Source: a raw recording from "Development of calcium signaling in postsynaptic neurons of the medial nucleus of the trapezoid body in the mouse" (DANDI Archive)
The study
The MNTB is a relay of glycinergic neurons in the auditory brainstem, each driven by a giant glutamatergic synapse, the calyx of Held. The authors image calcium in slices from mice aged one day to three weeks, spanning hearing onset at about day 12, while giving receptor agonists or trains of electrical stimuli.

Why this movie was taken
It is one of many recordings in the collection, made to examine calcium signalling through NMDA-type glutamate receptors. Mouse, postnatal day 7, sex unknown. NMDA is applied in a run that also tests the NMDA receptor blocker AP5; times, order and doses are not stored. Widefield GCaMP fluorescence, brighter when calcium rises. Left: fluorescence at fixed contrast, not corrected for bleaching. Right: dF/F against the first 40 s, roughly corrected for bleaching by region (dark grey no change, black -13.1%, white +39.2%), smoothed, background not subtracted. Motion is not corrected: paired light and dark edges suggest movement, slowly darkening cells may be bleaching, and bands or uniform shifts may be optical. 200 frames, about 9 s apart, over 29.91 min; one raw frame in three kept, pixels binned 3x3. Scale not recorded; orientation may be rotated or mirrored.

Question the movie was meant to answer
Does fluorescence in the MNTB change during the run with NMDA and AP5, when, and in which cells?

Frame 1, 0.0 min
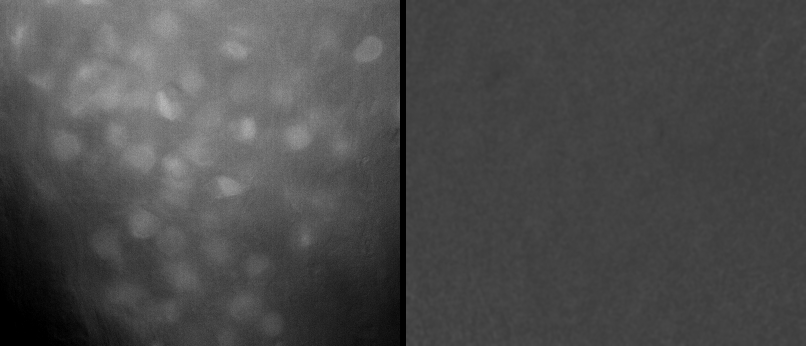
The principal neurons of the MNTB are at rest here, or at least at a steady baseline. They appear as a few dozen rounded somata, many blurred because they lie at different depths in the slice, and all carry GCaMP. A few are brighter than their neighbours, which could mean higher resting calcium, more indicator or a better focal position; one frame cannot separate these. The dF/F map is featureless, as expected inside its own reference period, so it shows only that no cell departs strongly from baseline at this moment.

In the intact brainstem, each neuron is driven by a calyx of Held and turns that excitation into glycinergic inhibition of other auditory nuclei. At postnatal day 7, before hearing onset, the calyx is still maturing, and other work shows slow NMDA-receptor currents in immature MNTB neurons that become much faster with age (PMC4929335). These receptors admit calcium once glutamate or NMDA binds, with co-agonist present, and depolarisation relieves magnesium block. Bath NMDA needs no release from the calyx and should raise somatic calcium directly, with voltage-gated channels and internal stores probably adding to it. It may also act on the calyx itself, where NMDA receptors damp release in rat pups of similar age (PMC5541344). AP5 competes for the glutamate site, so a response that it suppresses would point to NMDA receptors. The test is which somata brighten, and whether they recover.

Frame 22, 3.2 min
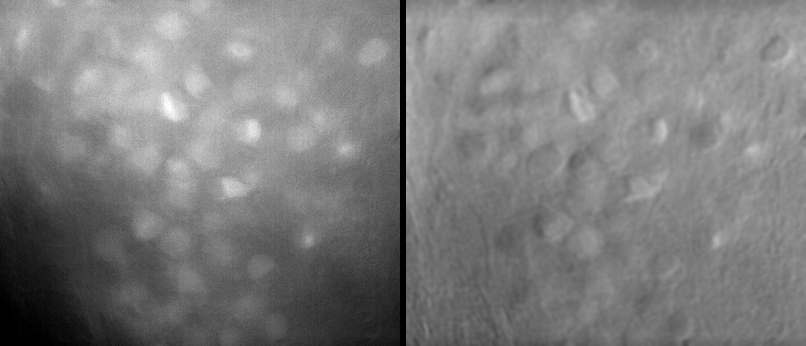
Calcium is probably rising in a subset of MNTB neurons, as expected if NMDA has reached the slice. Apart from one small bright profile that may start at 2.4 min, no soma clearly brightens until about 2.6 min. By 2.7 min several central cells, a touching pair further down and a few small bright profiles stand about 4-6% above their surroundings, and once slice movement is allowed for they fill as whole cells. Most were the sharper somata at rest. Drug diffusing to different depths could explain this order, as could differences in receptor number, magnesium unblock or indicator level.

The surrounding tissue rises too, from 2.6 min to about 14% above baseline by 3.2 min. Its side parts lead the cell-rich centre at 2.7-2.9 min, and the climb continues smoothly whether or not a dark marginal band is present. It may therefore combine calcium in dendrites and deeper cells with some scattered light, rather than being part of the optical bands. Some somata lag their surroundings or look darker, and crescent edges show that the slice has been shifting since the start, so these cells cannot yet be called unresponsive. Receptor identity still depends on AP5.

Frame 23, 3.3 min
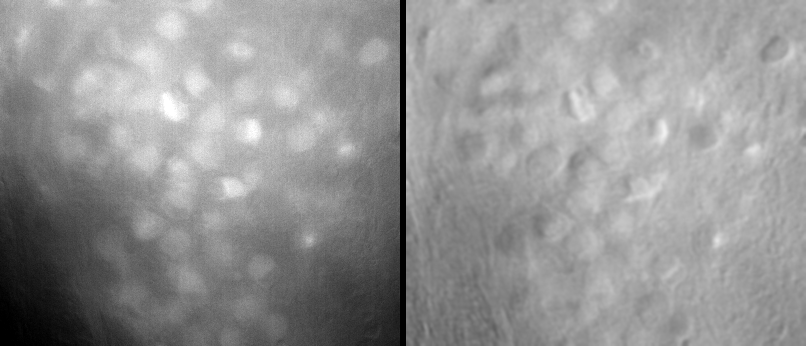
Calcium is rising across the MNTB at the fastest rate yet, about 7% of baseline in this 9 s step. The rise is shared by cells and the tissue between them but is not even: the cell-rich centre gains roughly twice as much as the tissue along one flank and overtakes it. That pattern fits dendrites and many out-of-focus somata loading with calcium better than a uniform optical change, although in a widefield image their light cannot be separated.

Against that background, a soma beside the touching lower pair now stands out where the tissue was flat, and a patch at one upper soma strengthens. The pair itself keeps brightening but stands out less, because the surrounding signal rises faster; its calcium has not begun to fall. Early and late cells are therefore responding out of step, probably through differing drug access, receptor density or depolarisation. The brightest central cells keep their one-sided edges, so displacement still distorts their apparent response. Nothing here yet identifies NMDA receptors or shows AP5 block.

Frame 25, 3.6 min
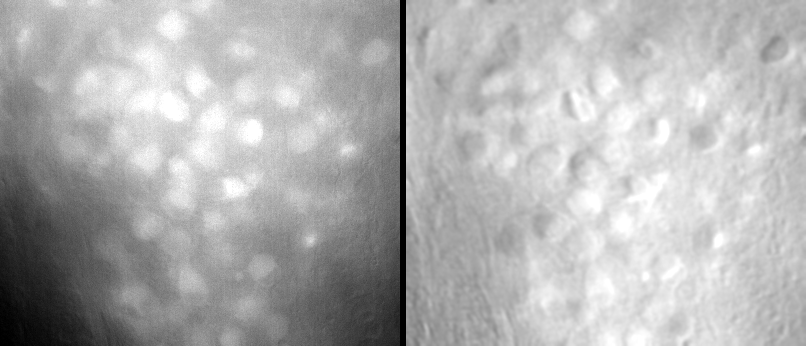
Calcium is now rising in many MNTB neurons at once, reaching about 29% above baseline across the middle of the field by 3.6 min. Two neighbouring somata in the centre of the nucleus brighten over both 9 s steps to about 37%, and the uppermost soma and several deeper, blurred ones at the lower end of the nucleus follow. These cells fill in as whole discs rather than one-sided crescents, which displacement alone would not easily produce. A steady climb over tens of seconds fits bath agonist building up in the slice, with NMDA-receptor entry probably reinforced by voltage-gated channels as the cells depolarise.

The surrounding tissue brightens too, more within the cell cluster than along its flanks, so dendrites and out-of-focus somata are likely contributors. The rise is already slowing in the last step. No neuron visibly recovers. The earliest central cells now seem to lag, but the brightest of them have reached the top of the raw display, so their peak in that view is hidden. A few somata still look dark, through weak responses or movement.

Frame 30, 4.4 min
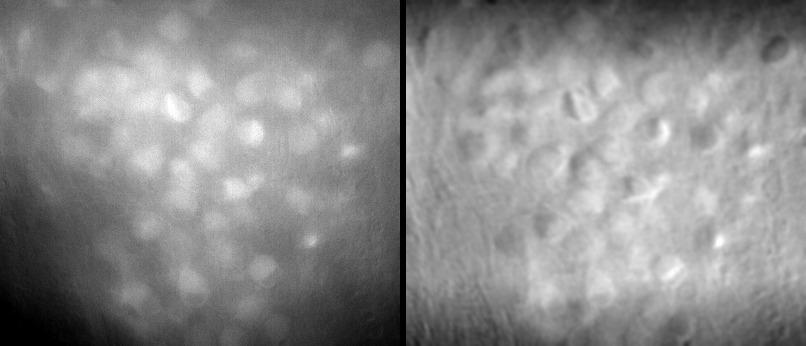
Calcium has probably passed its peak in many MNTB neurons and is falling, the first sign of recovery. The two central somata that filled in as whole discs fade from about 3.9 min and stand out only weakly by 4.4 min, and the uppermost soma also loses contrast. Recovery is not synchronous: a blurred soma near the lower end of the nucleus grows brighter at 3.9 min and holds to 4.2 min while the central cells decline. Later drug arrival or slower calcium clearance could explain that lag.

The fall could reflect NMDA washing out or receptors desensitising, with pumps, exchangers and mitochondria clearing calcium. AP5 block would look similar, so its timing is needed. Tissue between somata dims too, perhaps through falling dendritic calcium, though part may be optical. The dark bands at the upper and lower margins come and go within 9 s across cells and tissue alike, so they are not calcium. Persistent crescents and dark somata still mainly suggest displacement.

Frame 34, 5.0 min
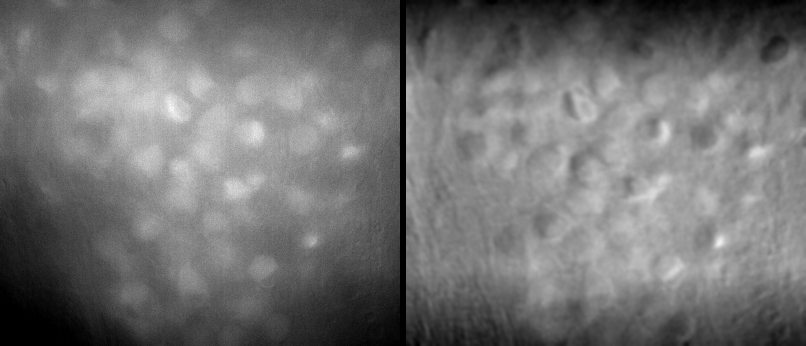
The MNTB neurons are clearing calcium, and the late-responding cells at the lower end of the nucleus have now joined the decline. Two blurred somata there still stand out as discs at 4.5 and 4.7 min, slightly more than the central late responders, then weaken by 5.0 min. The returning marginal band darkens this region too, so only their loss of contrast against adjacent tissue points to falling calcium, and the last step is uncertain.

A gradual fall over tens of seconds fits reduced NMDA-receptor entry while pumps, exchangers and mitochondria remove calcium; washout, desensitisation and AP5 remain indistinguishable. Recovery is far from complete: the tissue and cells in the middle of the nucleus still sit about 18% above baseline, more than half the peak. The crescents keep their shape as the discs fade, and so does a bright streak beside a second touching pair, nearer the centre than the pair that responded early. Once slice movement is allowed for, that streak hardly exceeds its surroundings, so it mainly records displacement rather than sustained calcium.

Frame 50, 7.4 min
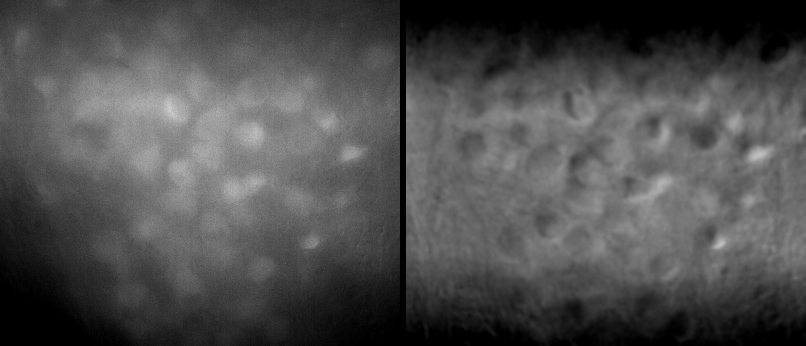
The MNTB neurons are still recovering slowly, and no second calcium rise appears. The signal across the middle of the nucleus falls to half its peak by about 5.7 min, but is still about 10-12% above baseline at 7.2-7.4 min, and even the uncorrected fluorescence remains above its starting level. The bright discs in the centre and at the lower end flatten into their surroundings between 5.0 and about 6.2 min, so somata and the tissue between them now decline together. The slow tail could reflect NMDA leaving the slice gradually, some continuing receptor entry, or mitochondria handing back calcium they took up at the peak; washout, desensitisation and AP5 remain inseparable.

Several somata look darker than their surroundings, including one below the centre that becomes a dark disc by 6.6 min. Somatic bleaching beyond the regional correction, or focus drift, is likelier than calcium below rest. The streak on a lower soma fades gradually, so part of it may have been calcium. The second touching pair's streak and a few small bright profiles toward the side margin persist, from displacement or slow recovery. The deep marginal darkening at 7.4 min reverses repeatedly beforehand, so it is optical.

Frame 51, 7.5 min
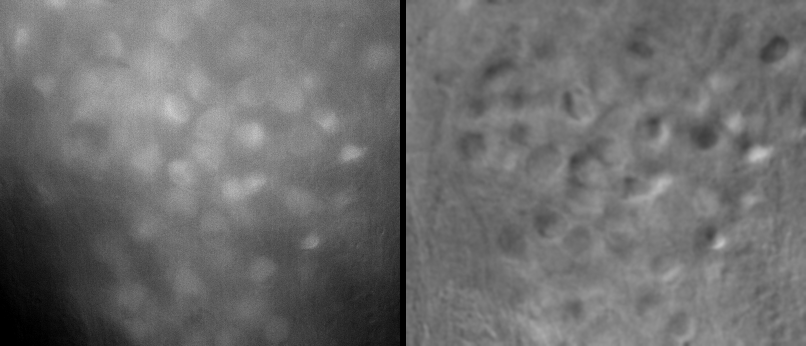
The MNTB neurons show no new calcium change over this 9 s step, so the slow recovery from the first response simply continues, with the middle of the nucleus still about 10% above baseline. The dark upper and lower margins clear at once, across cells and tissue alike, while the somata in the middle of the nucleus keep the same contrast. So this is the optical band lifting again, not a calcium rise in the marginal neurons.

With the band gone, somata near both margins can be compared with their neighbours. Several are dark discs or carry a dark edge, like those in the centre, and they were already faintly visible within the band, so they did not just dim. The deficit is therefore spread through the nucleus but differs from cell to cell, which fits uneven somatic bleaching or slight movement. AP5 could also lower resting calcium if ambient glutamate keeps some NMDA receptors open, but without its timing that is a guess. The second touching pair's streak and the small bright profiles persist unchanged.

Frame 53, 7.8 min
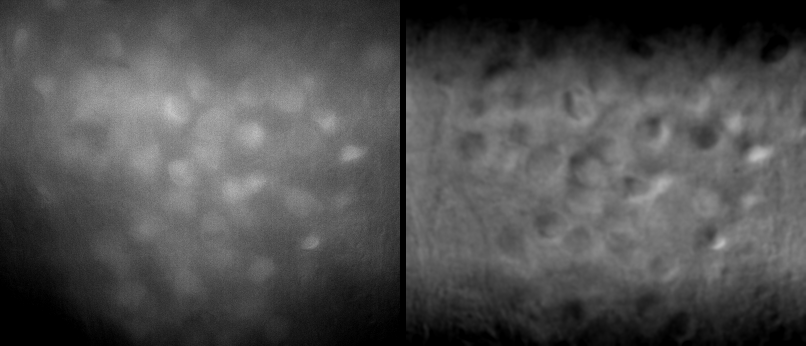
The MNTB neurons show no new calcium rise over these two steps, and their slow recovery continues, with the middle of the nucleus still about 9-10% above baseline. The upper and lower margins darken again by 7.7 min and stay dark at 7.8 min, but neurons and the tissue between them dim together, and the marginal somata remain outlined inside the band. This is the optical band returning, not calcium falling in those cells. In the middle of the nucleus the dark discs, the touching pair's streak and the small bright profiles all hold their contrast.

Extrusion therefore exceeds whatever entry remains only slightly, and no large, sustained spontaneous rise interrupts the decline. That is plausible in a slice: before hearing onset, bursts in MNTB neurons are driven from the cochlea (PMC8871368), which is normally absent from the preparation. Sampling every 9 s could still miss brief transients, so the cells need not be electrically silent.

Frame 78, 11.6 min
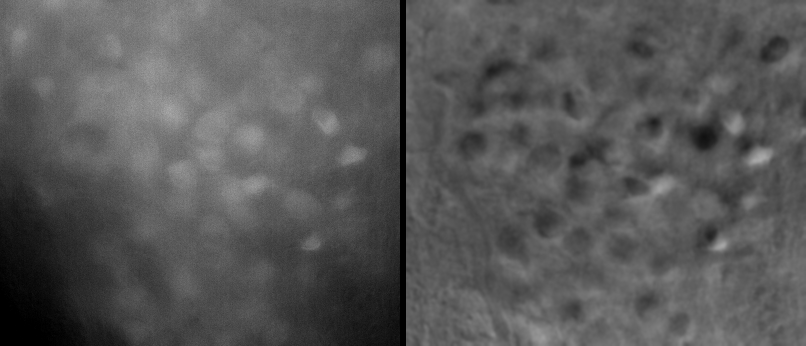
The MNTB neurons show no second calcium rise over these nearly four minutes; instead the tail of the first response keeps falling. Across the middle of the nucleus the signal drops from about 9% to about 4.5% above baseline, in cells and the tissue between them together. A shared decline this slow fits NMDA leaving the slice and calcium being pumped out as entry dwindles, but bleaching faster than the linear correction assumes would add to it. No soma fills in as a bright disc, and washout, desensitisation or AP5 could each be at work.

Other changes differ between cells. One soma between the centre and the side margin darkens steadily from 7.8 to 11.6 min, and several others become clearer dark discs, while the optical bands come and go independently. Bleaching or focus drift explains this better than further extrusion. Focus probably contributes, because many broad somata look flatter in the raw image while a small profile near the side margin sharpens. NMDA-induced swelling could also dilute the indicator, but no enlargement is evident.

In the touching pair, one soma darkens as its partner's bright streak shortens but persists. That opposite change fits drift better than sustained calcium.

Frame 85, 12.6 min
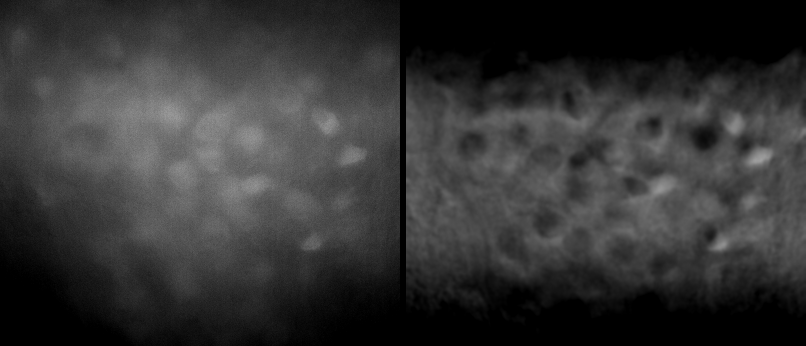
The MNTB neurons show no new calcium rise over this minute, and the tail of the first response is now small: the middle of the nucleus drifts from about 4.5% to 3% above baseline. At this level further extrusion and bleaching cannot be told apart, because the uncorrected fluorescence is just returning to its starting value. No soma fills in as a bright disc from 11.6 to 12.5 min. The dark discs, the touching pair and the small bright profiles near the side margin all keep their contrast, and the darkest soma shows no clear further decline. There is no sign that NMDA is driving a new response in this quiet phase, though brief transients between samples could be missed.

The abrupt darkening of both margins at 12.6 min is the optical band again, absent from the frames just before. It dims neurons and the tissue between them together within one step, while central somata keep their contrast with adjacent tissue. A synchronous calcium fall confined to two straight-edged strips has no plausible cellular cause. Marginal somata are now lost below the display floor, so only the central neurons can be judged at this moment.

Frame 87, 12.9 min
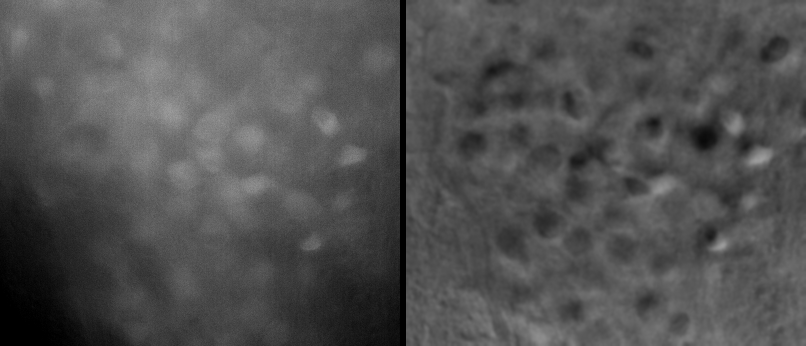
The MNTB neurons remain in the quiet phase, with no new calcium rise over these 18 s. The marginal darkening lifts partly at 12.8 min and completely by 12.9 min, restoring neurons and intervening tissue together, so this is the optical band clearing rather than calcium entering those cells. In the middle of the nucleus the dark discs, the touching pair and the bright profiles keep their contrast.

The uncovered marginal somata can be judged again. Several are dark discs or have dark edges and none is a bright disc, so no sustained calcium rise was left hidden there, though a brief one could have been missed. Their deficit resembles that of the central cells, which fits in-focus somata losing signal through bleaching or drift more than the tissue that dominates the regional correction. The lower bright profile still abuts a dark patch, again favouring displacement over sustained calcium. Nothing here separates AP5 block from washout or desensitisation.

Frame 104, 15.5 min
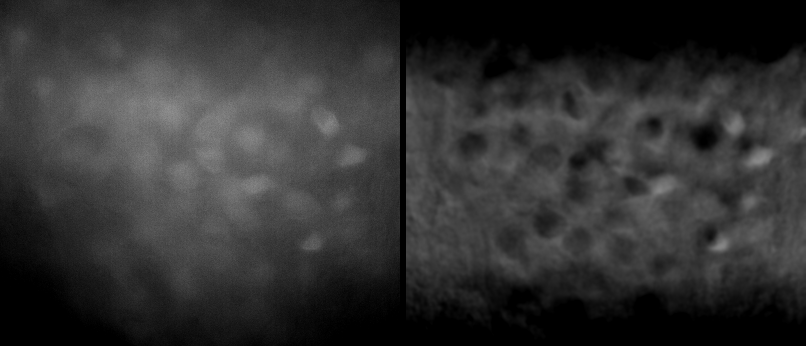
The MNTB neurons show no new calcium rise through these two and a half minutes, and no soma fills in as a bright disc. The signal across the middle of the nucleus drifts down by another 2-3% to about baseline, in cells and tissue together; this is either the last of the recovery or bleaching that the correction misses. The dark discs, the touching pair and the small bright profiles hold their contrast. The marginal band comes and goes, appearing faintly at 14.6 min, absent at 15.0 min and deep at 15.5 min, when it hides the marginal somata, so only the central neurons can be judged at the end.

The long quiet phase also bears on cell health. In cultured cortical neurons, excitotoxic glutamate exposure can cause a delayed, lasting calcium rise that coincides with mitochondrial depolarisation (PMC9313431). None is visible here, so the earlier load probably stayed within what these cells can clear.

The central dark discs are no longer clearly deepening, and the slice is almost still. Continued somatic bleaching should widen the deficit unless the correction now keeps pace, so a focus shift that has settled is the likelier cause.

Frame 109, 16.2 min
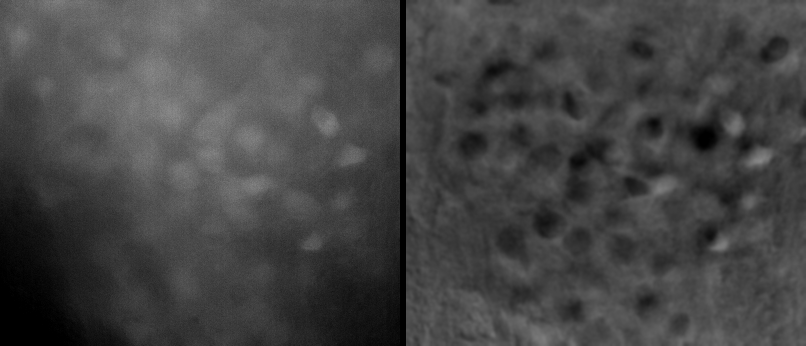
The MNTB neurons remain in their quiet phase, and no soma fills in as a bright disc over these 40 s. The marginal band lifts at 15.6 min, returns faintly at 15.9 to 16.1 min and clears again by 16.2 min, dimming or restoring cells and intervening tissue together. The uncovered marginal somata are dark discs or have dark edges, as they did at 12.9 min, so the band hid no sustained calcium rise.

Central dark discs, the touching pair and the small bright profiles keep their contrast throughout. This stability favours a settled focus shift, with bleaching now roughly matched by the correction, over calcium still falling in the somata. A steady AP5-induced lowering of resting calcium would also look flat, so it is not excluded. Calcium entry and clearance probably remain balanced, but whether NMDA is absent, blocked or acting on desensitised receptors stays unresolved.

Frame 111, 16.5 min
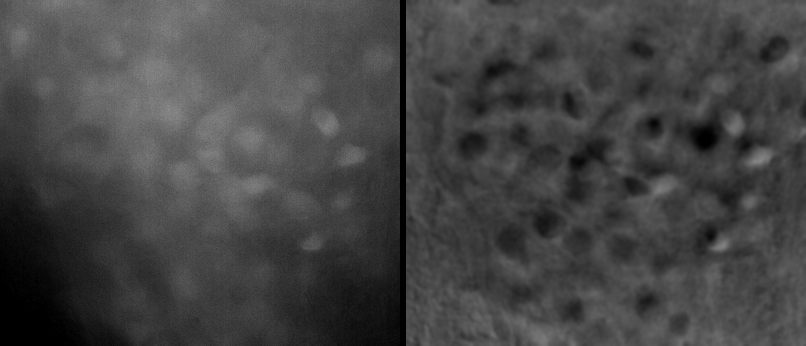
The MNTB neurons show no calcium change over these 18 s, so the quiet phase continues. Both margins darken deeply at 16.4 min and recover by 16.5 min, with neurons and intervening tissue dimming and returning together. This is the optical band again; the marginal somata reappear as the same dark discs they were at 16.2 min, so no lasting calcium change was hidden there. Central dark discs, the touching pair and the bright profiles near the side margin keep their contrast. A faintly bright soma above those profiles also stays about as it was, so it gives no evidence of a new response.

The result adds only that calcium entry and clearance still look balanced at this sampling rate. Whether NMDA is absent, blocked by AP5 or acting on desensitised receptors remains open; a second rise after a known drug change would be the informative test.

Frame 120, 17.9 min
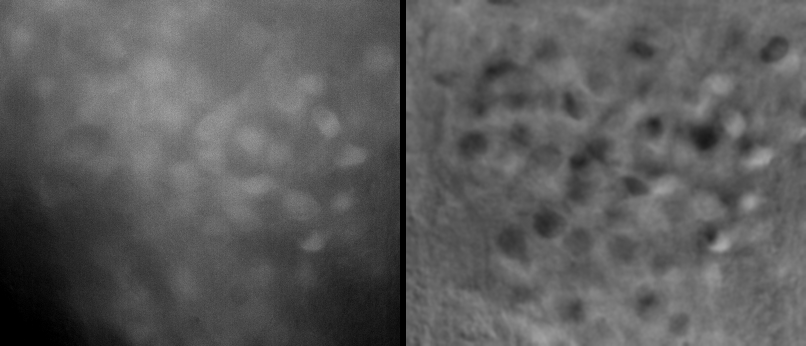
Calcium is probably rising again across the MNTB, ending the long quiet phase. The signal turns upward between 16.5 and 16.7 min, climbs smoothly by about 7% of baseline, and is nearly level from 17.6 min. Almost the whole field takes part: central somata, flank tissue and even the dark discs all lift by roughly 5-7%. A few cells rise further. The soma above the bright profiles near the side margin brightens as a whole disc by about 9%, along with a short process beside it, probably a proximal dendrite or axon, and a smaller soma lower on that side does the same.

The extra gain in whole somata argues for calcium, while the shared part probably mixes dendrites and deep cells and could include an optical offset. The rise is about a quarter the size of the first and slower, but comparably widespread. The marginal darkening at 17.1-17.3 min is only the passing band. A second NMDA exposure, partly blocked by AP5 or acting on desensitised receptors, would fit a small rise, but so would AP5 washout with NMDA present. The bright profiles themselves gain least; displacement could hide a response in them.

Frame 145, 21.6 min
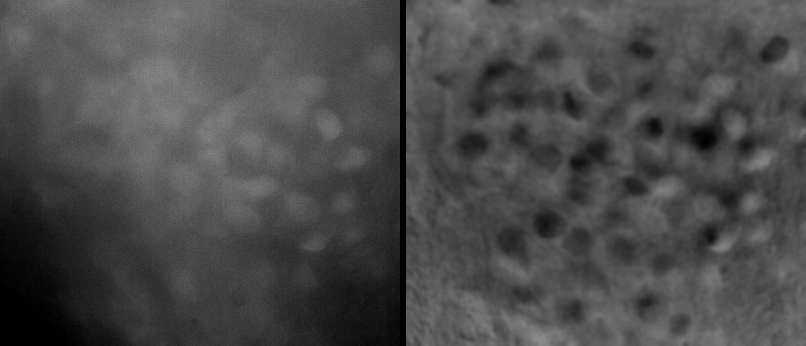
Calcium is probably falling again across the MNTB after the small second rise. The signal holds at about 6% above baseline until 18.5 min, then declines to about 1% by 21.6 min. Nearly all of this fall is shared by cells and the tissue between them, which fits calcium leaving somata and dendrites together, with returning optical offset or uncorrected bleaching possibly adding to it. The cells near the side margin that rose furthest, the soma above the bright profiles, its short process and the small lower soma, lose only a little contrast against their surroundings.

A slow decline over about three minutes fits reduced NMDA-receptor entry with continued calcium extrusion, but washout, desensitisation and AP5 cannot be separated. It returns the nucleus to baseline sooner than the first response did, as a smaller load should.

A faint profile becomes clearer beside the lowest bright one, while a dark patch strengthens between the two lower somata. The slice shifts again early in this interval, the image softens and the bright neighbour loses contrast, so focus drift or movement is likelier than one late-responding neuron.

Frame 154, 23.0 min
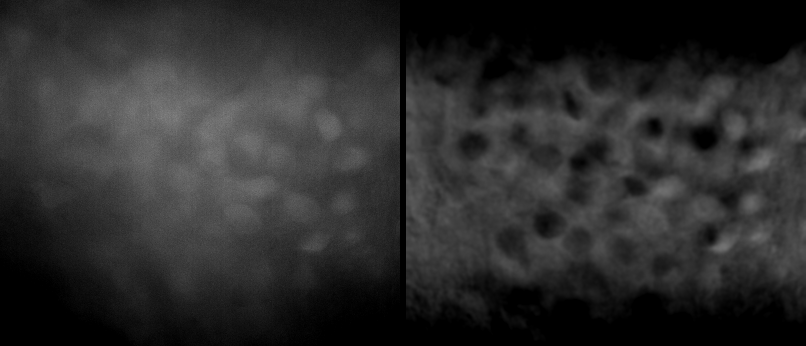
The MNTB neurons have settled again: the slow decline after the weak second rise has flattened, and no soma gains or loses calcium visibly over these 80 s. Near the side margin, the soma above the bright profiles, its short process and the two lower somata stay slightly brighter than their surroundings, while the central dark discs keep their contrast. Calcium entry and extrusion therefore look balanced again. The leftover brightness could be slow clearance or a little remaining NMDA-receptor entry, but the lowest bright profile and its newer neighbour also persist unchanged, which fits a lasting focus shift at least as well.

The margins darken at 21.9 min, recover by 22.1 min and darken more deeply at 23.0 min, with cells and tissue dimming together, so this is the optical band. The marginal somata looked unchanged when it lifted, but they cannot be judged now. A plateau still does not separate AP5 block from washout or desensitisation.

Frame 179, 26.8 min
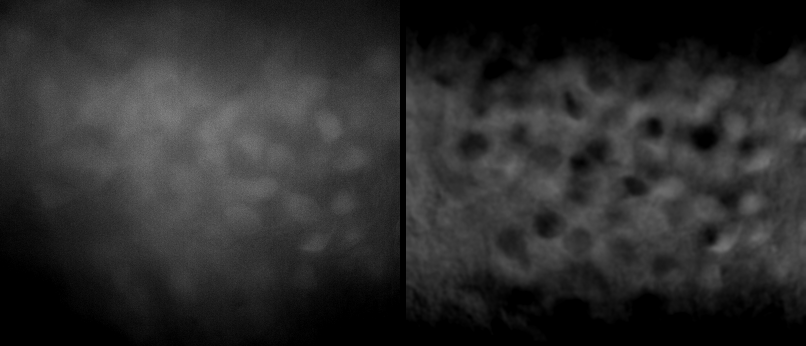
The MNTB neurons show no third calcium rise over nearly four minutes. The signal across the middle of the nucleus stays within about 1% of baseline, and near the side margin the small lower soma and the short process stand out about as much as before, while the broad soma beside them remains faint. Entry and extrusion therefore look balanced, although a correction fitted to the end of the run would also hide a slow final change. Lasting contrast in those few cells is weak evidence for residual NMDA-receptor entry, because brightness held this steadily suits cells that have come into better focus. The two upper bright profiles lose contrast over the same minutes, which suggests that small focus changes continue.

The central dark discs hold their contrast. The marginal band comes and goes every few frames before darkening again at 26.8 min. While it is absent from 25.3 to 26.2 min, the marginal somata are the same dark discs as before, so it hid no sustained rise. Continued quiet is compatible with washout, AP5 block or desensitisation alike.

